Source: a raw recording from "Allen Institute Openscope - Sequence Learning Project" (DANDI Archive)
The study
Head-fixed mice on a running wheel passively watch three 2 s greyscale natural movie clips (A, B, C) while four visual cortical areas are imaged at two depths each, before, during and after training on the fixed order A-B-C. It asks whether cortical neurons come to predict a learned sequence, and whether this is common to several areas.

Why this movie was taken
It is one of many recordings, not chosen for its content, and may be uneventful. It is a training session, repeats 159-169 of 500, about 16 min in, with two earlier training sessions on record. Awake male mouse 683238, 102 days old, Cux2-CreERT2;Camk2a-tTA;Ai93(TITL-GCaMP6f); lateromedial visual cortex (LM), 159 um deep, two-photon. GCaMP6f in upper-layer excitatory neurons brightens when a cell fires. Left: fluorescence, fixed contrast. Right: same field as dF/F against each pixel's clip median, 0% black to +29% white, extra smoothing, dim pixels damped; decreases are not shown. Flickering speckle is noise. Four raw frames averaged per frame, about 0.42 s apart, 142 frames, 0-59.32 s; 1.21 µm pixels. Clips run back to back: A starts at 0.8 s and every 6 s after, B 2 s later, C 4 s later. Recorded running speed is 0 throughout. Motion-corrected by the authors; bleaching uncorrected.

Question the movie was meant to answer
Does fluorescence in this field change during the repeated clips, where and when, and does any change relate to the sequence?

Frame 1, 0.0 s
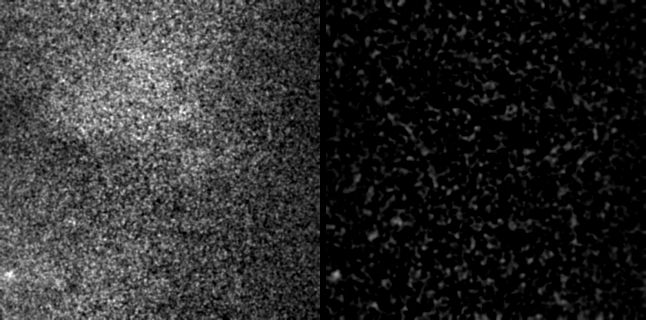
Excitatory neurons of upper layer 2/3 in LM, a higher visual area fed strongly by V1, are being watched through their calcium. When such a cell spikes, voltage-gated channels admit calcium, GCaMP6f binds it and brightens, then dims over some hundreds of milliseconds, so a brief burst should fill only one to a few of these frames. Layer 2/3 firing is typically sparse, with excitation held in check by local interneurons, which are unlabelled here. Feedforward input can drive cells to particular clip features, while feedback and recurrent synapses could, in principle, carry an expectation of the next clip. The test is whether activity recurs at a fixed point in the 6 s A-B-C cycle.

At this moment the mouse is stationary and clip C is partway through, with A due at 0.8 s. The population looks mostly quiet: diffuse fluorescence, probably neuropil with some out-of-focus cells, dominates, and few cell bodies stand out. One compact spot near the edge is bright and also above its own median, so it may be an active soma or process; two fainter patches nearby are weaker candidates. The thin, broken line in dF/F could be a dendrite, but noise could produce it. One frame cannot link any of these to the clip.

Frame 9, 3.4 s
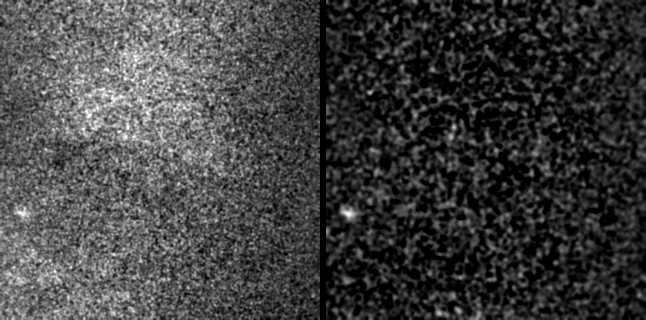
A small group of neighbouring excitatory neurons fires during clip A, then falls quiet as B begins. One soma-sized spot lights up by 1.3 s, about half a second into A. By 1.7 s it has dimmed while two neighbours have brightened, and at 2.1 s it flares again as they fade. This staggered order suggests separate bursts in different cells, probably driven by successive features of the clip, and argues against a shared shift of the tissue. All are near background by 2.9 s, as expected for fast GCaMP6f decay once spiking stops.

Another probable cell near the edge is faint at 2.9 s and brighter at 3.4 s, early in B. Diffuse fluorescence jumps as A begins (0.8 s) and again early in B (3.4 s). Each jump is about as large in dim tissue as over the bright neuropil, and the tissue does not shift sideways. Neuropil activity should scale with how brightly the tissue is labelled, so most of this is probably screen light reaching the detector.

The edge spot seen at 0 s faded by 1.3 s, consistent with a brief transient during C; the thin line did not persist and was probably noise. One pass cannot separate clip responses from spontaneous firing, so the next A, at 6.8 s, is the test.

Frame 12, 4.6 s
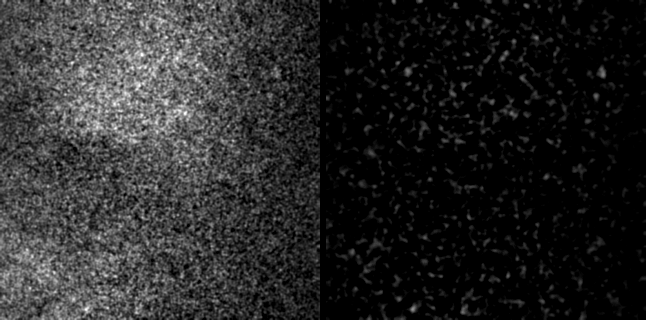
The edge neuron stops firing during B and its calcium clears. It is bright at 3.4 s, dimmer at 3.8 s, barely above its surroundings at 4.2 s and gone by 4.6 s. A fall that fast fits a short burst followed by calcium extrusion and GCaMP6f unbinding, with little continued spiking, and its compact shape supports one soma. Nothing yet ties the burst to a feature of B; the same point in the next cycle falls near 9.4 s.

No other cell fires convincingly, and the few small specks at 4.6 s are about as weak as the noise. That does not mean the others are silent: under population-imaging conditions most single spikes and many pairs go undetected in such mice [PMC8060029].

Diffuse dF/F, still raised at 3.8 s, eases at 4.2 s and drops across the whole field at 4.6 s, near the switch to C. The drop is about as large in the dimmest tissue as over the bright neuropil. A loss of shared neuropil input should be smaller where there is less indicator, so a fall in screen light late in B is the likelier cause, and this is not a sequence response by the cells.

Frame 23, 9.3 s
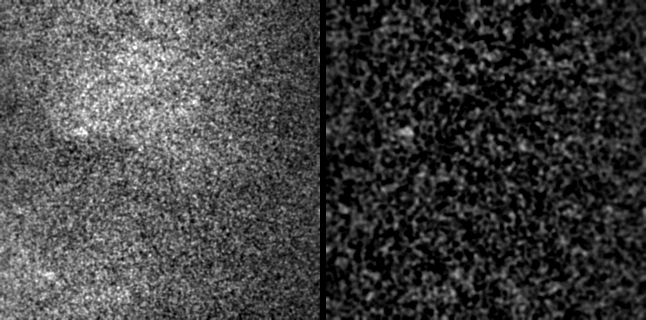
From a little over 1 s into the second A, one layer 2/3 neuron fires strongly and is quiet again early in B. Its soma is undistinguished at 7.6 s, bright at 8.0 s, saturates the dF/F scale at 8.4 s, is fading at 8.8 s and is near background at 9.3 s, as expected for a brief burst followed by calcium clearance. A weaker probable cell peaks with it at 8.4 s and also fades. A third, beside a dark band that is probably a vessel shadow, is weakly raised from 8.0 to 9.3 s, so its activity or lingering calcium spans the A-to-B switch. It lies at the site of the soma that flared in the first A (1.3-2.5 s), so the same cell has probably fired in A on both passes, later and more weakly this time. Two passes cannot exclude chance.

The edge neuron does not clearly repeat its early-B burst by 9.3 s. Diffuse dF/F is high early in B again, but also as C starts (5.0 s) and around A's onset (6.7 s). The jump into C is about as large in dim tissue as over bright neuropil, so these swings probably follow screen brightness rather than neuropil or brain movement.

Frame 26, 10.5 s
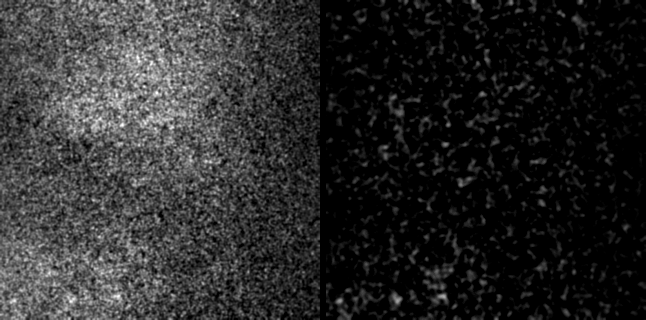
The population moves through B with only sparse firing. The cell beside the vessel shadow settles, weak at 9.7 s and lost in background by 10.1 s, so its calcium from the A-to-B switch was cleared. The edge neuron that burst early in the first B brightens weakly for one frame at 9.7 s, a tentative repeat at about the same point of the clip. Meanwhile another probable neuron near the edge turns on at 9.7 s and is still visible at 10.1 and 10.5 s, in both raw fluorescence and dF/F. Holding one position over three frames favours a short run of spikes over noise. A neighbour brightens only at 10.1 s, a weaker candidate.

Diffuse fluorescence drops across nearly the whole field at 10.5 s, just before C, matching the phase of the 4.6 s drop. The timing therefore supports a link to the clip. But the fall from 9.7 s is the same size in the dimmest and the brightest tissue, which neuropil losing shared input would not produce and a fall in screen light would.

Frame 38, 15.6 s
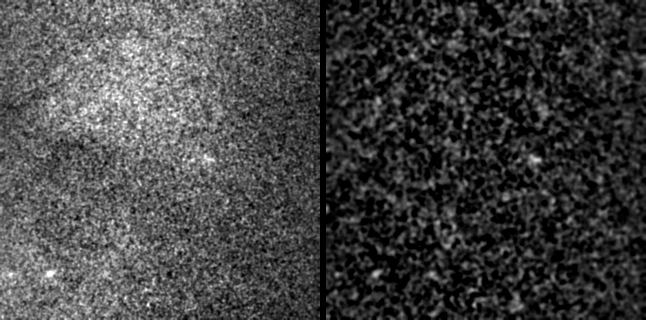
The neuron near the edge that fired in the second A fires strongly again during the third. Its soma is not distinct at 13.0 s, is appearing at 13.5 s, is bright at 13.9 and 14.3 s (1.1-1.5 s into A) and has mostly faded by 15.1 s. It lies at the site active at 8.0-8.8 s, so this is probably one cell firing in mid-to-late A on two successive passes, although it was quiet in the first. It brightens again, weakly, at 15.6 s in B, after that dip, which suggests a few new spikes rather than a long tail of calcium. A faint spot in the dim corner of the field also appears at 13.9 s, a weak candidate.

A second edge neuron, a candidate at 10.5 s, lights up in late C (12.2-12.6 s), fades by 13.0 s and returns at 13.9 s. Firing in two clips argues against tuning to one clip alone. A third, deeper inside the field, brightens at 15.6 s.

Diffuse dF/F is high early in B for a third time and is also raised at 11.4 s in C, as it was early in the previous C. Repetition across clips fits stray screen light following the clips.

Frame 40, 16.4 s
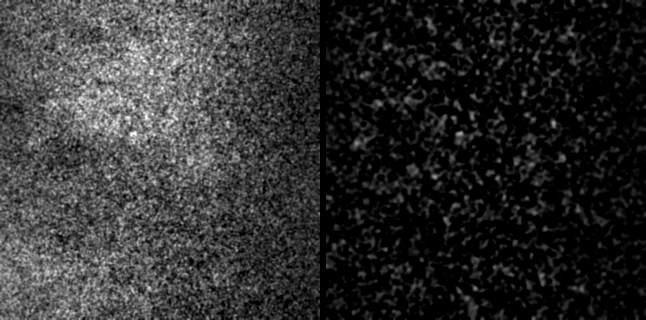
The neurons that were active early in B fall quiet as the clip nears its end. The edge cell and the deeper cell, both distinct at 15.6 s, are near background by 16.0 s. Spiking has probably stopped and calcium is being cleared; the tissue does not shift sideways, though a brief depth shift could also dim both together. One soma-sized spot beside the brighter neuropil appears at 16.4 s in both raw fluorescence and dF/F. It is weak, but it lies where one of the neighbours fired in the first A (1.7 s), so it is probably that neuron, now active late in B.

Diffuse dF/F falls across the field in two steps, at 16.0 and 16.4 s. This is the third late-B decline in three cycles, close to the predicted 16.6 s, so a link to the clip is now more plausible. The fall is equal in dim and bright tissue, however, as stray screen light would make it, whereas neuropil losing input should dim most where the tissue is brightest. None of this shows prediction of C.

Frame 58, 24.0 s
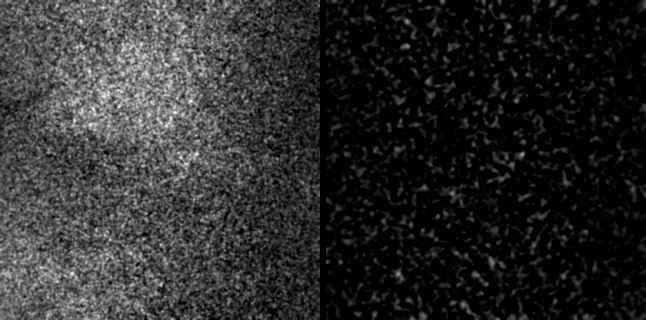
Layer 2/3 neurons fire one after another from the start of C through the fourth A and into B, then return to quiet. The weak candidate of 16.4 s brightens further at 16.8 s, as C begins, and fades by 17.2 s. As A begins (18.9 s), one soma beside the bright neuropil and another near the edge stand out. Neither is raised in the frame before, so a fast response to A fits, though spikes in the last moments of C cannot be excluded. Both are lost by 20.2 s. The 16.8 s cell is bright again from 19.4 to 20.2 s, mid-A, so it fires across the B-to-C change and in A and is not selective for one clip. At 21.5 s, early in B, another soma saturates dF/F, then has cleared by 22.7 s, suggesting a brief burst. No convincing cell remains in C after that.

Diffuse dF/F is high early in B for a fourth time, low by 22.7 s, and also high as A begins, as at 0.8 s. These swings recur with the clips but are about equally large in dim and bright tissue, so they point to screen light rather than neuropil.

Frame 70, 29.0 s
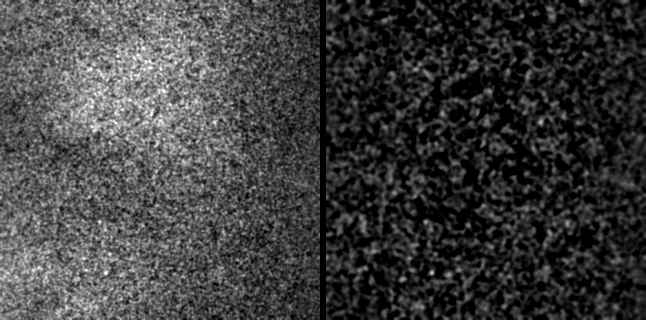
Two layer 2/3 neurons are active at the change from C to A, and both have fired in A before. The cell beside the bright neuropil is raised at 24.8 s and gone by 25.7 s. It lies at the site that lit up at 18.9 s, so the same cell has probably fired at A's onset twice running, in each case with no rise in the frame before. The other, near the edge, is bright at 24.8 s, saturates dF/F at 25.7 s and is almost lost by 26.5 s. It is the cell active in A at 8.4 and 13.9 s, so it has fired in three of five A clips, mostly after the first second. At 26.1 s the faint spot in the dim corner returns at the same mid-A phase as at 13.9 s.

In B, the edge cell from early in the first B fires again (27.8-28.2 s), an intermittent repeat of a B response.

Diffuse dF/F is high early in B for a fifth time, collapses by 28.6 s, and rises again at 29.0 s, just into C. Dim tissue gains about as much as bright tissue, so this probably reports screen light following the clips.

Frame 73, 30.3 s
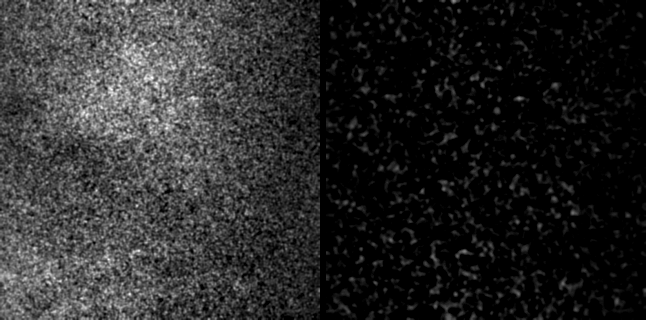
Layer 2/3 stays mostly quiet through the first three-quarters of C, with one probable neuron firing briefly. Near the edge of the field, a soma-sized patch is not distinct at 29.0 s, stands out in both raw fluorescence and dF/F at 29.4 s (about 0.6 s into C), is faint at 29.9 s and lost by 30.3 s. That quick rise and slower fade fit a few spikes followed by calcium clearance. Whether it responds to a feature of C cannot be judged from one pass; the same phase next falls near 35.4 s. Smaller specks do not hold their positions, so they are probably noise.

Diffuse dF/F remains high at 29.4 s, then falls in two steps to a very low level by 30.3 s, dim margins included. This is a second decline, distinct from the late-B low just before C: the diffuse level was also raised early in C and low later in it at 5.0-6.3 and 11.4-12.2 s. A change in screen light within the clip fits better than a loss of neuropil input, because dim and bright tissue fall by similar amounts.

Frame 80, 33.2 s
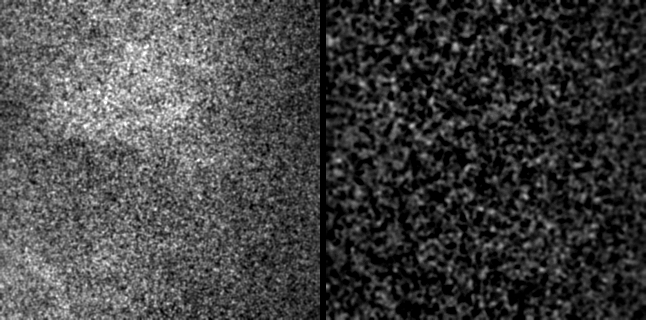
Layer 2/3 stays nearly silent through the change from C to A and most of the sixth A. A probable neuron beside the bright neuropil brightens weakly at 31.1 s, about 0.3 s into A, and is not distinct by 32.0 s. The cell that fired at A's onset in the last two cycles does not burst there now; its site is only weakly raised at 31.6-32.0 s, later than before. No soma fires convincingly in mid-to-late A, unlike earlier passes. Even cells that repeat at a phase of A therefore skip it or respond weakly. In V1, natural-movie responses are likewise sparse, well-timed episodes with stochastic spiking [PMC8397750].

Diffuse dF/F is very low at 32.4 s, edges up at 32.8 s as B starts, then climbs across the field at 33.2 s without any dominant soma. This is the sixth early-B high in six cycles, a firm link to the clip. The dim margins rise strongly too, so screen light is the main suspect, although bright tissue gains somewhat more here and could include some neuropil. It follows B's onset, so it gives no evidence of prediction.

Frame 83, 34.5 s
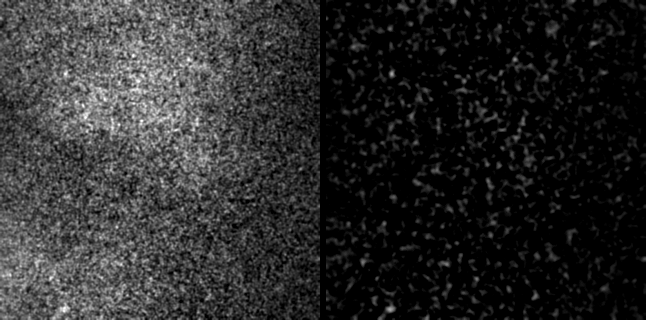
Layer 2/3 stays sparse through the rest of B while the shared fluorescence collapses just before C. Diffuse dF/F remains high at 33.7 s, eases at 34.1 s and falls sharply at 34.5 s with no soma leading the change. Late-B declines have now come in all six cycles, so the link to the clip is strong. Because this one precedes C (34.8 s), it cannot be a response to C. It is also unlikely to be anticipation or loss of neuropil drive: the fall is the same size in the dimmest tissue as over the bright neuropil, as a drop in screen light late in B would make it.

Individual neurons contribute little. An edge spot, faint at 33.2 s, brightens at 33.7 s, fades at 34.1 s and is lost by 34.5 s, which could be a few spikes in a cell partly outside the field. At 34.5 s another edge spot stands out in both raw fluorescence and dF/F against the darker background, a weak candidate until it persists.

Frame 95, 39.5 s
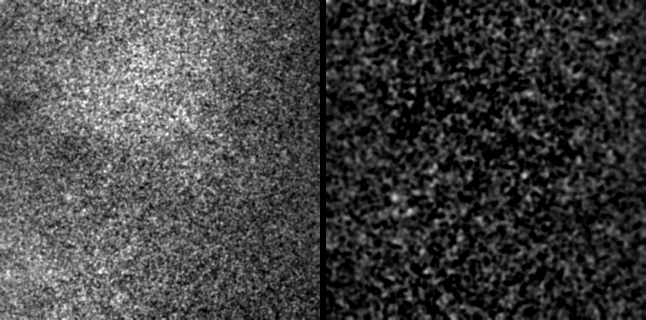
One layer 2/3 neuron fires strongly as A begins (36.8 s), while the rest of the population stays nearly silent. Its soma, at the margin of the brighter neuropil, is indistinct at 36.2 and 36.6 s, saturates dF/F at 37.0 s, is dimmer at 37.4 s and is lost by 37.9 s, as expected for a brief burst followed by calcium clearance. It lies at the site that lit up at A's onset at 18.9 and 24.8 s, so this is probably the same cell, firing there in three of the last four cycles. The sudden rise with none in the preceding frame favours a fast response to A; spikes in the last moments of C remain possible. The faint dim-corner spot is weakly raised again in mid-to-late A (37.9-38.7 s).

The edge candidate at 34.5 s did not persist, and the early-C edge cell does not clearly repeat at 35.3 s, so that burst was unreliable or spontaneous. Diffuse dF/F is low at 38.3 s and high at 39.5 s, the seventh early-B high in seven cycles. The rise is nearly equal in dim and bright tissue, which points to screen light. Two neighbouring spots at 39.5 s are weak candidate cells.

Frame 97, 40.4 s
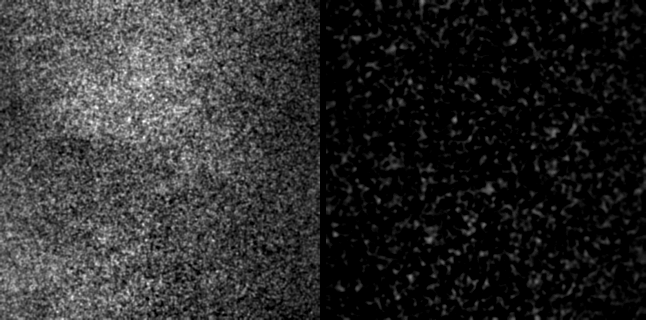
One layer 2/3 neuron fires through the middle of B, then goes quiet as the clip nears its end. The stronger of the two candidates at 39.5 s holds its place and brightens at 40.0 s (1.2 s into B), in both raw fluorescence and dF/F, so it is very probably a soma firing a short run of spikes. By 40.4 s it is lost, which fits rapid calcium clearance; the tissue does not shift sideways. Its neighbour fades by 40.0 s and remains doubtful. This is not the cell that fired early in B at 3.4 and 27.8 s, nor the one at 21.5 s, so different neurons fire in B on different passes. Its next test is near 46.0 s.

Diffuse dF/F eases at 40.0 s and collapses at 40.4 s, just before C, as in every earlier cycle. The link to the clip is clear, but the dim margins fall nearly as much as the bright neuropil. Screen light falling late in B explains that better than shared neuropil activity, and nothing here shows anticipation of C.

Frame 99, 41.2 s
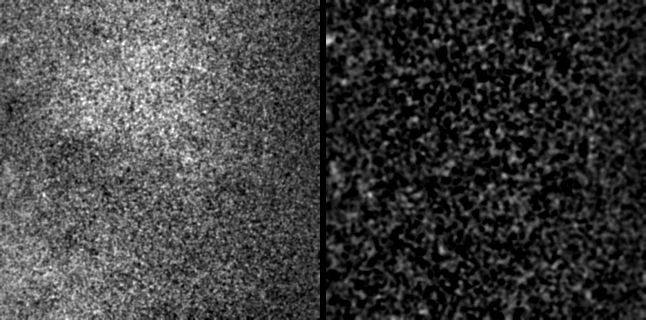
Layer 2/3 enters C with little somatic firing, while the shared fluorescence recovers from its late-B low. Diffuse dF/F edges up at 40.8 s, as C starts, and rises further by 41.2 s across most of the field with no soma leading it. It has risen early in each previous C as well. Most of the rise is present in the dim margins, so the new clip's light is the likely source; bright tissue gains somewhat more, so a small neuropil response could be added to it.

One possible neuron at the edge of the field becomes bright at 41.2 s in dF/F, with a faint counterpart in raw fluorescence. It could be a cell starting to spike about 0.4 s into C. It lies at the site that brightened in B at 33.2-34.1 s, which supports a real cell partly outside the field and argues against selectivity for one clip. It is not the patch seen early in C at 29.4 s. The mid-B neuron stays quiet, so its burst was brief.

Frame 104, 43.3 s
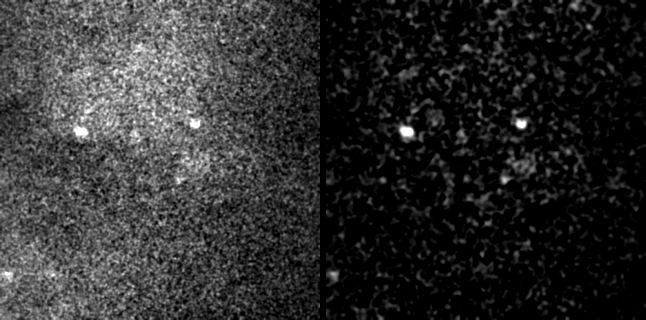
Layer 2/3 goes from brief, scattered firing in C to its strongest shared activation so far as A begins (42.8 s). Mid-C, one soma brightens at 41.7 s as a ring, as expected when GCaMP6f stays out of the nucleus, and has mostly dimmed by 42.1 s while another briefly peaks, at the site active mid-A at 19.4-20.2 s. The edge spot from 41.2 s holds its place until 42.1 s, so it was probably a real cell.

At 42.9 s, the neuron that marked A's onset at 18.9, 24.8 and 37.0 s saturates dF/F again. A second, at the site that flared in the first A, is only faint then but saturates at 43.3 s, while the first remains bright and an edge cell is active. This stagger argues against a shared tissue shift. The onset cell has now fired in the first frame of A in four of five cycles, never with a clear rise in the frame before, so a fast response to A is the simplest reading; anticipation is not needed.

Diffuse fluorescence jumps at 42.9 s, dim margins included, probably mostly from screen light. By 43.3 s the bright neuropil stays raised after the margin has fallen, which suggests some real local activity.

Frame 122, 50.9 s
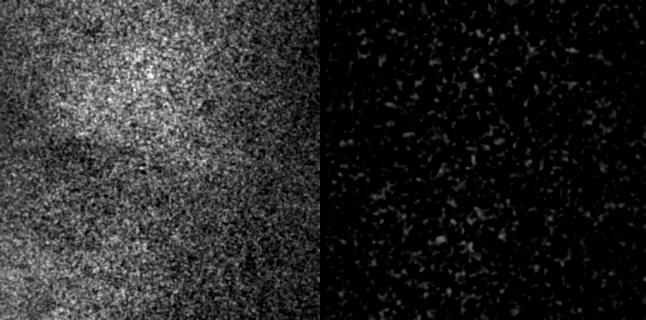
The neurons recruited at the start of A fall silent at different times. The onset cell is lost by 44.2 s. The edge cell stays bright until 45.4 s and is gone by 46.3 s. The cell at the margin of the bright neuropil dims only partly in late A, flares again at 45.0-45.4 s as B begins and is quiet by 46.7 s. That second flare needs renewed spiking, so this cell fires in A and B.

A new group then fires in C. An edge soma is brightest at 47.5 s, a second beside it at 48.0 s, and two weaker cells deeper in the field also brighten; all are quiet at 48.8 s. The two weaker cells return during A (by 50.1 s), so they are active in both clips. At 49.2 s, 0.4 s into A, the margin cell fires again and fades by 50.5 s. It has now fired in A on four passes (1.3, 8.4, 43.3, 49.2 s). The onset cell skips this pass.

Diffuse swings become smaller and their mean lower after about 44 s, while the tissue's own contrast is unchanged. Less stray light is therefore likelier than quieter neuropil. The level is low at the start of B (50.9 s), with no anticipatory rise.

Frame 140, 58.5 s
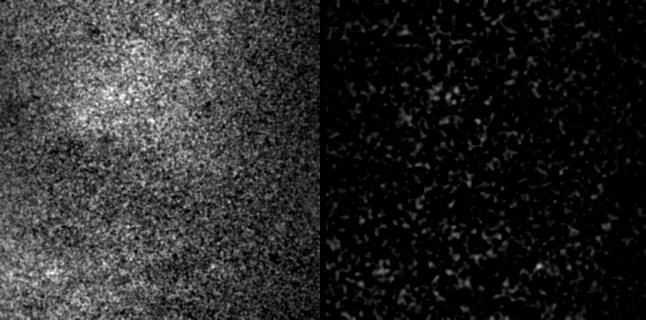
One layer 2/3 neuron at the field's edge stays active from B through C, much longer than most earlier cells. It is the soma that fired in the previous C (47.5-48.4 s). It appears at 51.3 s (0.5 s into B), stays near the top of the dF/F range from 51.7 to 54.3 s, is weaker at 54.7 s and nearly gone at 55.1 s, as A begins. GCaMP6f normally decays too fast for one brief burst to last over 3 s, so the cell probably kept spiking across the clip change, which argues against tuning to one clip. A weaker cell deeper in the field fires in the same B (51.3-52.2 s).

A second bright cell, beyond the bright neuropil, lights up at 54.7 s, in a frame that straddles A's onset, fades at 55.1 s and is gone by 56.4 s. It is not the cell that marked earlier A onsets, which skips this pass too. For this single burst, late-C drive and a fast response to A are inseparable.

Diffuse dF/F is high early in B (57.2-57.6 s) and low just before C (58.5 s), dim margins included, again as screen light would be. Somatic firing is sparse and variable, and prediction is not shown.

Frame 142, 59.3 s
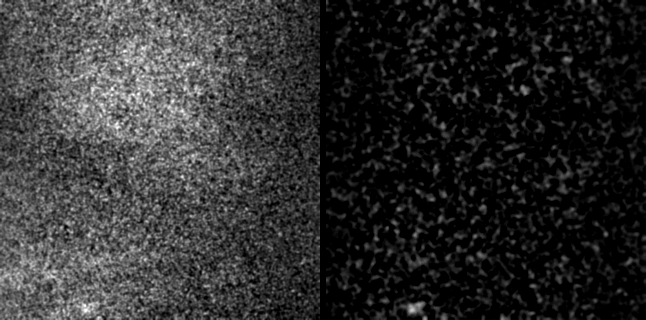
A small set of layer 2/3 neurons fires as B gives way to C (58.8 s), then most fall quiet. A soma near the field's edge, indistinct at 58.5 s, saturates dF/F at 58.9 s and is much dimmer but in the same place at 59.3 s, as expected when a brief burst ends and calcium is cleared. Its site was also weakly raised in the first frame or so of C in several earlier cycles (16.8, 29.0, 47.1, 53.0 s), so this is probably a cell that responds to C's onset, usually with few spikes and now strongly. No clear rise precedes C, so anticipation is not needed to explain it.

A weaker neighbour and a distant cell beyond the bright neuropil brighten with it and fade by 59.3 s. The neighbour lies at the site of the cell that fired in three A clips, and the distant one at the site lit at 54.7 s, so neither is selective for C.

Diffuse dF/F recovers only weakly at 59.3 s, dim margins included. The recording ends with sparse, variable firing, a few cells that repeat at one point in the cycle, a shared signal that is probably mostly screen light, and no demonstrated prediction.

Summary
Layer 2/3 excitatory neurons in LM combine visual drive from V1 with feedback and recurrent input, while inhibition probably keeps their firing sparse. Spikes admit calcium, which GCaMP6f reports as a brief brightening. Over ten A-B-C cycles in a stationary mouse, usually none to three somata were active at once, and most transients cleared within about a second. Many sites could be followed across cycles. One neuron lit up in the first frame of A at 18.9, 24.8, 37.0 and 42.9 s. Another, at the margin of the bright neuropil, fired in A at 1.3-2.5, 8.0-8.8 (weakly), 43.3-44.6 and 49.2-50.1 s, and on into B at 45.4 s. A third fired in mid-to-late A at 8.0-8.8, 13.5-14.7 and 24.8-26.1 s. Others fired in two clips, and one edge cell stayed active from B through C (51.3-54.7 s), which probably needed repeated spiking. Behind these events, diffuse fluorescence rose and fell with the clips, but about equally in dim and bright tissue, so it is probably mostly screen light.

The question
Yes in part. Fluorescence changes in single somata and across the whole field. Several somata prefer one point in the cycle: A's onset (above), mid-A for a faint cell in the dim corner (weakly or clearly in seven of ten passes, clearest at 13.9 and 26.1 s), and C's onset for an edge cell (weak at 16.8, 29.0, 47.1 and 53.0 s, strong at 58.9 s). The last two keep their phase when half the cycles are held out. These cells still skip passes, as expected of sparse natural-movie responses. The diffuse signal is locked to the cycle most strongly, high early in B (3.4, 9.7, 15.6, 21.5, 27.4, 33.2, 39.5, 57.6 s) and low before C (4.6, 10.5, 28.6, 34.5, 52.6 s), with lesser rises as A and C begin. Cycle position explains about half its variance. Its size does not grow with tissue brightness, and sideways movement is excluded. The A-onset and C-onset cells show no clear rise in the frame before their clip, so ordinary responses to the clips suffice. Prediction is not shown, nor can one fixed-order session exclude it.

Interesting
1. The A-onset neuron fired in four of five successive cycles, within about half a second of A's start, then skipped the last two. It could respond to A's first image or to the C-to-A change. The repeat is fairly secure; whether the order matters is unknown. Average all 500 repeats, then test the cell with shuffled clip orders, where A follows other clips or grey.

2. The edge cell active at 51.3-54.7 s outlasted a clip change, although most bursts were brief, and had also fired in the previous C. It could carry slow recurrent or state-related activity rather than a clip feature. Prolonged activity is secure; its cause is a guess. Compare its deconvolved activity with pupil size and blank-screen periods, checking for axial drift.

3. The diffuse signal is probably an imaging effect that could pass for a sequence response. The darkest tissue follows a similar time course in V1 and PM of two other mice watching the clips (r about 0.77), though less well in PM of this mouse (0.43), and shared visual drive could add to those matches. A small remainder in the bright neuropil, slightly higher in A, may be neural. Record with the laser shuttered, regress out clip luminance, and see what is left.

